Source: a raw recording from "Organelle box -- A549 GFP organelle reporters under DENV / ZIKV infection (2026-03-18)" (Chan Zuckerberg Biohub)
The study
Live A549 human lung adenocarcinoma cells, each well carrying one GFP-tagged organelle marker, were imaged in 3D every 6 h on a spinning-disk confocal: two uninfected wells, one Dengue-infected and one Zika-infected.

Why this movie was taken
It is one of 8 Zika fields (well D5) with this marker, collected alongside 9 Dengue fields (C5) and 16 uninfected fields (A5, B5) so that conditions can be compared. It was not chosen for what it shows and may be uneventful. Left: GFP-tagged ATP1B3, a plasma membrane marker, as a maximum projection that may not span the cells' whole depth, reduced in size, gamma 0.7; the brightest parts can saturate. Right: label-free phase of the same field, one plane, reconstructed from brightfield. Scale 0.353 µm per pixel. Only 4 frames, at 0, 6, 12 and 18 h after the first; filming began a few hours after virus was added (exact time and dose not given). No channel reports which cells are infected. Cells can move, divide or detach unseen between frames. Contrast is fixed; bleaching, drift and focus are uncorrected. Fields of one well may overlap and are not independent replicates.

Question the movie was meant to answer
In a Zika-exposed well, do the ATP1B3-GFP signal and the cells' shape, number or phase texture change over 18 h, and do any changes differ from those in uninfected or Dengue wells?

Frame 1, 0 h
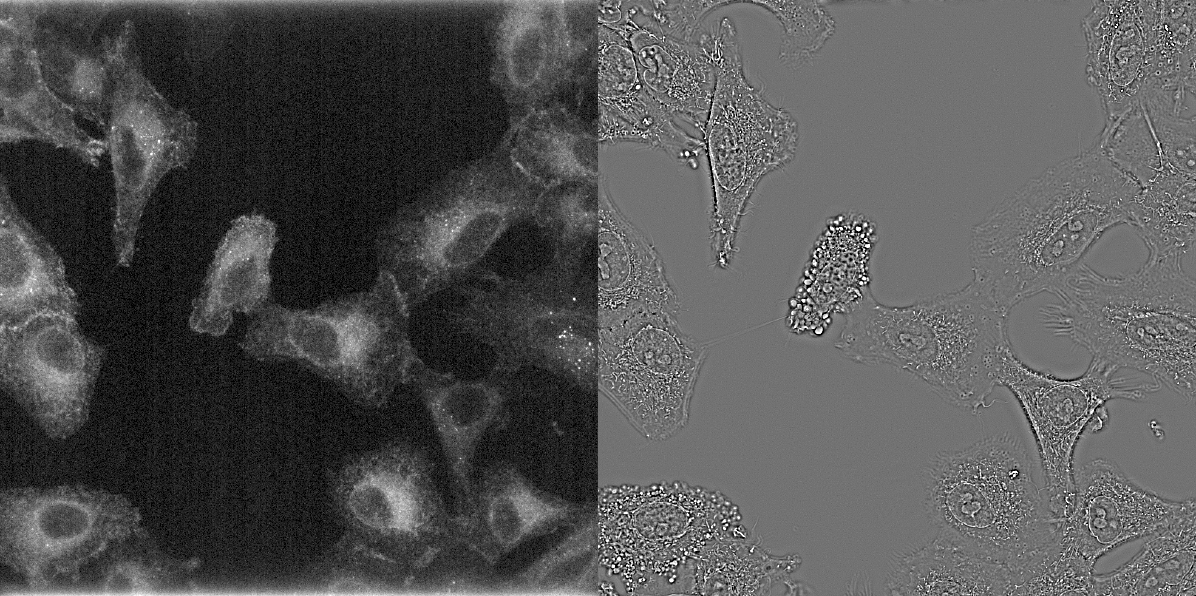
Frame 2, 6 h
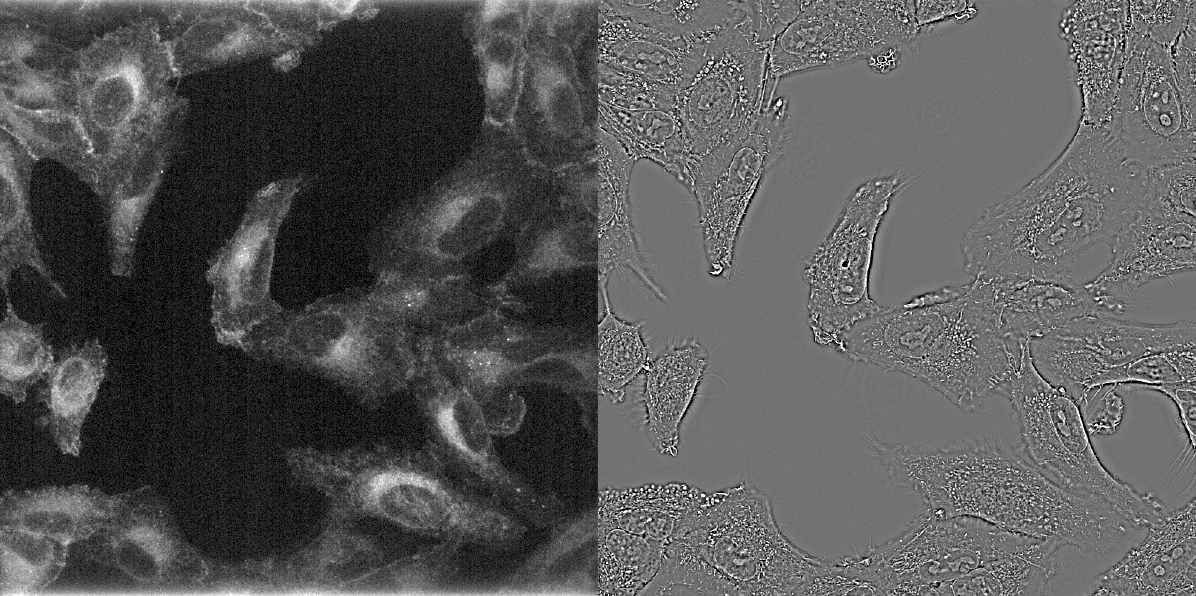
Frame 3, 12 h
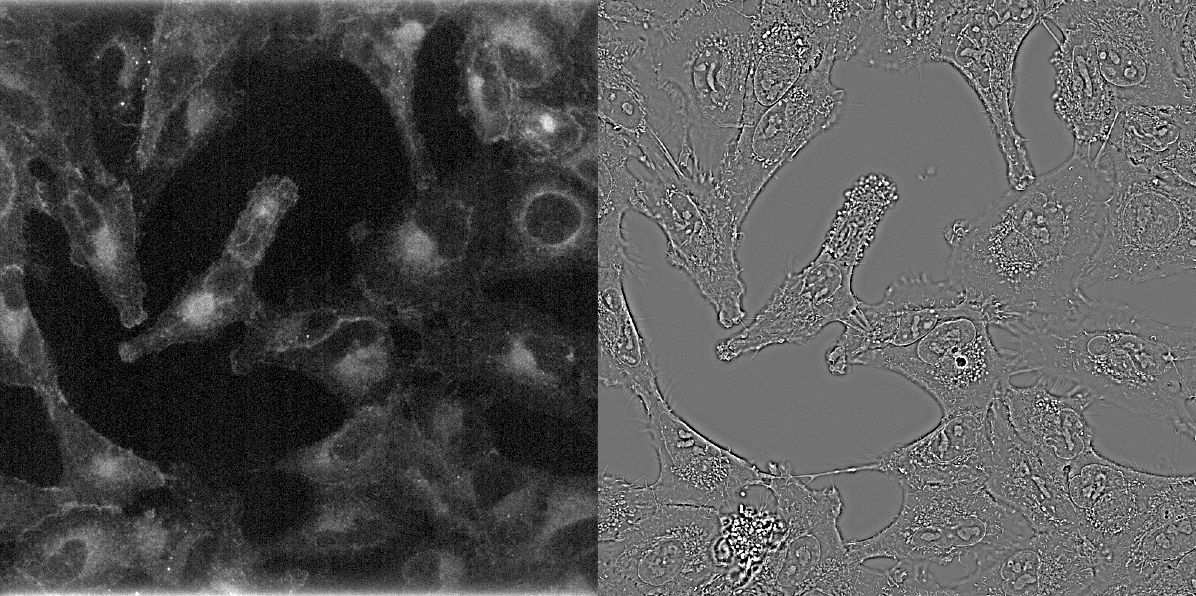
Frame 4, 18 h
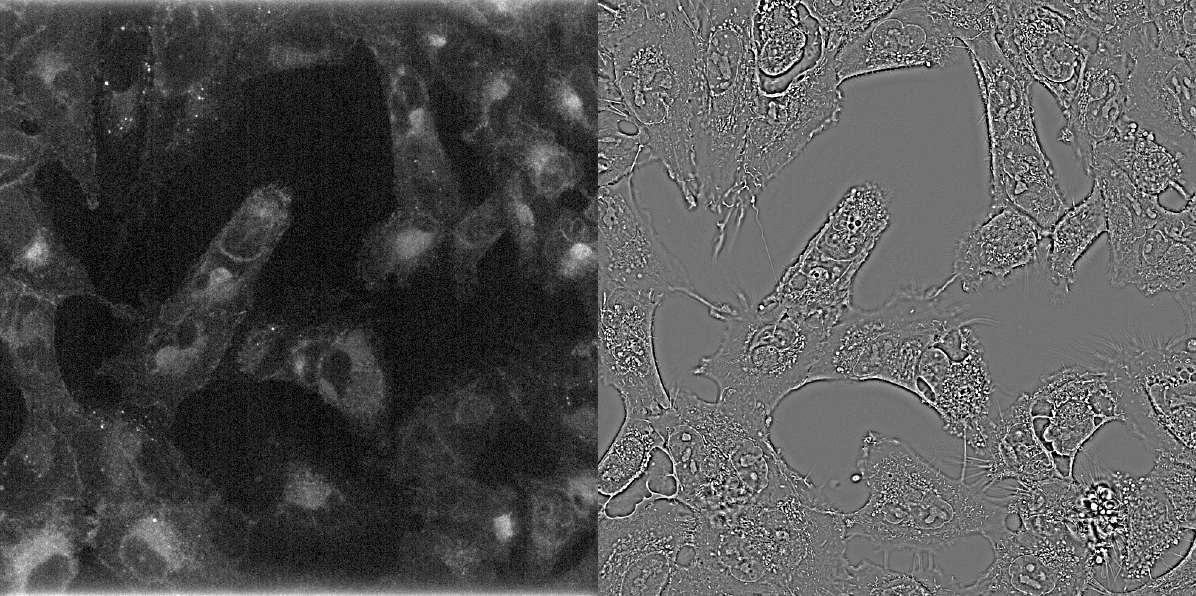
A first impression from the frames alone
ATP1B3 perinuclear pool changes form, from broad crescents hugging the nucleus to compact rounded bodies, while the rest of the cell dims. Seen: at 6 h the perinuclear pool is often a broad crescent wrapped along the nucleus. By 12-18 h many cells instead hold a rounded, fairly even body beside the nucleus, with dim margins and cytoplasm. Earlier notes measured typical signal about a third lower, with little change in the uninfected fields compared. Known: the beta subunit must leave the ER with alpha to reach the surface, and Zika can condense ER beside a bent nucleus. Inference: a globular body fits ATP1B3 caught in condensed ER, and fits less well with simple dimming of an unchanged Golgi. Golgi compaction in crowded or rounded cells remains possible.

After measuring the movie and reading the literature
Zika-exposed cells: pump protein gathers beside nucleus
In one Zika-exposed well, small compact bodies of a tagged membrane-pump subunit made up 84 of 345 bright pools at 12-18 h against 13 of 179 in two uninfected fields, which fits, but does not prove, Zika's known packing of the cell's internal membranes into a body beside the nucleus.

What cannot be decided comes first. No channel marks infected cells, ER or Golgi, and all Zika fields come from one well. So the shape change is measured, but its cause is inferred.

ATP1B3 is a subunit of the sodium pump. In uninfected A549 cells the tagged protein marks cell edges, a broad cap beside the nucleus and often a faint nuclear-envelope rim. The rim suggests that part of it lies in the endoplasmic reticulum (ER).

In the Zika field the cap often gives way to a compact body. Compact pools rise from 3/33 at 0 h to 12/38 at 6 h and 19/48 at 12 h. Pools under 80 µm2 at 12-18 h number 84/345 in three Zika fields (26/92, 20/123, 38/130), 13/179 in two uninfected fields and 10/85 in Dengue. In shuffled late crops I scored 13 bodies in 36 for Zika and none in 24 for uninfected, having already seen the movies.

Several results limit this. The 80 µm2 cut was chosen after a sweep, and at 200 µm2 ZIKV_5 overlaps uninfected fields. ZIKV_1 starts at 12/43, and ZIKV_5 falls to 12/61 at 18 h. Median pool contrast does not rise in those two fields. Uninfected cells also hold some bodies.

Cell signal falls 25-33% from 6 to 18 h in Zika fields, 24% in Dengue, and little in uninfected fields. The bodies dim too: 87 to 78 in the main movie, 141 to 72 and 118 to 72 in the others. Dimming around a steady body is therefore a feature of the main movie only, and trapping of the protein is not supported.

The best explanation, about 60%, is Zika's known gathering of ER into one juxtanuclear viroplasm that dents the nucleus, slower in Dengue (PMC8699624; live ER in PMC10754076). One inspected body overlies a textured phase disc pressing into the nucleus. Compacted Golgi is the main rival, about 25%: many bodies are wedges among granules, and Golgi lies at the viroplasm.

Maximum projection may hide hollow cores or exaggerate compactness in thick cells. It is applied to every well, so alone it should not separate them. Dimming alone is unlikely to shrink the pools, since Dengue dims without shrinkage.

What remains new is only the marker: a sodium-pump subunit showing a body like one already described with ER markers. ER, Golgi and double-stranded RNA stains, surface labelling and further wells would decide.

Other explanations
1. Compacted Golgi or recycling compartment (about 25%). For: wedge-shaped juxtanuclear pools among granules, similar pools in some uninfected cells, and Golgi and centrosome lie at the viroplasm. Against: Golgi is reported as more dispersed in Zika-infected SNB-19 cells. Untestable here.
2. A difference of well D5 unrelated to virus (about 7%). For: all Zika fields share it, and ZIKV_1 starts high. Not excluded.
3. Crowding or rounding (about 4%). Against: the main movie (cell cover 0.77-0.80 late) exceeds uninfected2_2 (0.75-0.78), and uninfected1_5 (0.91-0.94) stays low on the <80 µm2 count.
4. Dimming, bleaching or noisier outlines as whole cause (about 4%). For: all three Zika fields dim. Against: DENV_6 dims 24% yet its median pool area does not shrink (115 to 127 µm2, against main 151 to 93, ZIKV_5 159 to 82, ZIKV_1 112 to 83); bleaching alone is opposed by steady uninfected signal.
Projection: a maximum projection keeps the brightest plane, can hide a hollow core, stack overlapping cells or make a thick region look compact, and may miss depth. It is the same in all wells, so would not by itself give the Zika-uninfected difference, but thicker or rounder Zika cells could contribute. The detector also picks up some overlaps and debris.

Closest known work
Nearest, opened: PMC8699624 (passages read). Zika condenses ER into a toroidal or spherical juxtanuclear viroplasm with a concave nucleus, 23% at 12 h and 79% at 24 h, slower in Dengue. Same: position, time scale, nuclear indentation, Zika ahead of Dengue. Differs: SNB19 cells, ER and viral markers, mostly toroids. Its text cites Figure 1 for the ER equivalent. Left as new: only that a sodium-pump subunit marker in live A549 cells shows a similar body.
PMC10754076 (opened): live ER marker in HeLa converges into perinuclear compartments from about 16 h, over 80% of Zika-infected cells at 32 h, Dengue too.
PMC13517270 (opened): NS3 alone makes a similar body; Golgi at its surface or core.
PMC9640912 (opened): Dengue raises perinuclear ER signal in live U2OS cells; intensity, not shape.
PMC7073107 (opened): high CO2 retains Na,K-ATPase beta in ER of alveolar cells, with A549 work; no virus or condensed body.
PMC7363852 (opened): pump inhibitors block Zika; no relevant localisation passage found.
PMC7708840 and PMC8435300: abstracts only, Zika ER matrices and factories.

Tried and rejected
A first blob count gave a similar late excess but used a ring that included cell-free area; replaced by a cell-masked ring. Looser size limits weaken or remove the ZIKV_5 excess. My earlier statement that surroundings dim more than the body is withdrawn as general: true for compact bodies in the main movie only. Viewing other8 by name failed. At 0 h, shuffled crops gave 1 body in 12 Zika and 1 in 8 uninfected, so bodies are not unique to exposed cells. Cells were not tracked between frames.

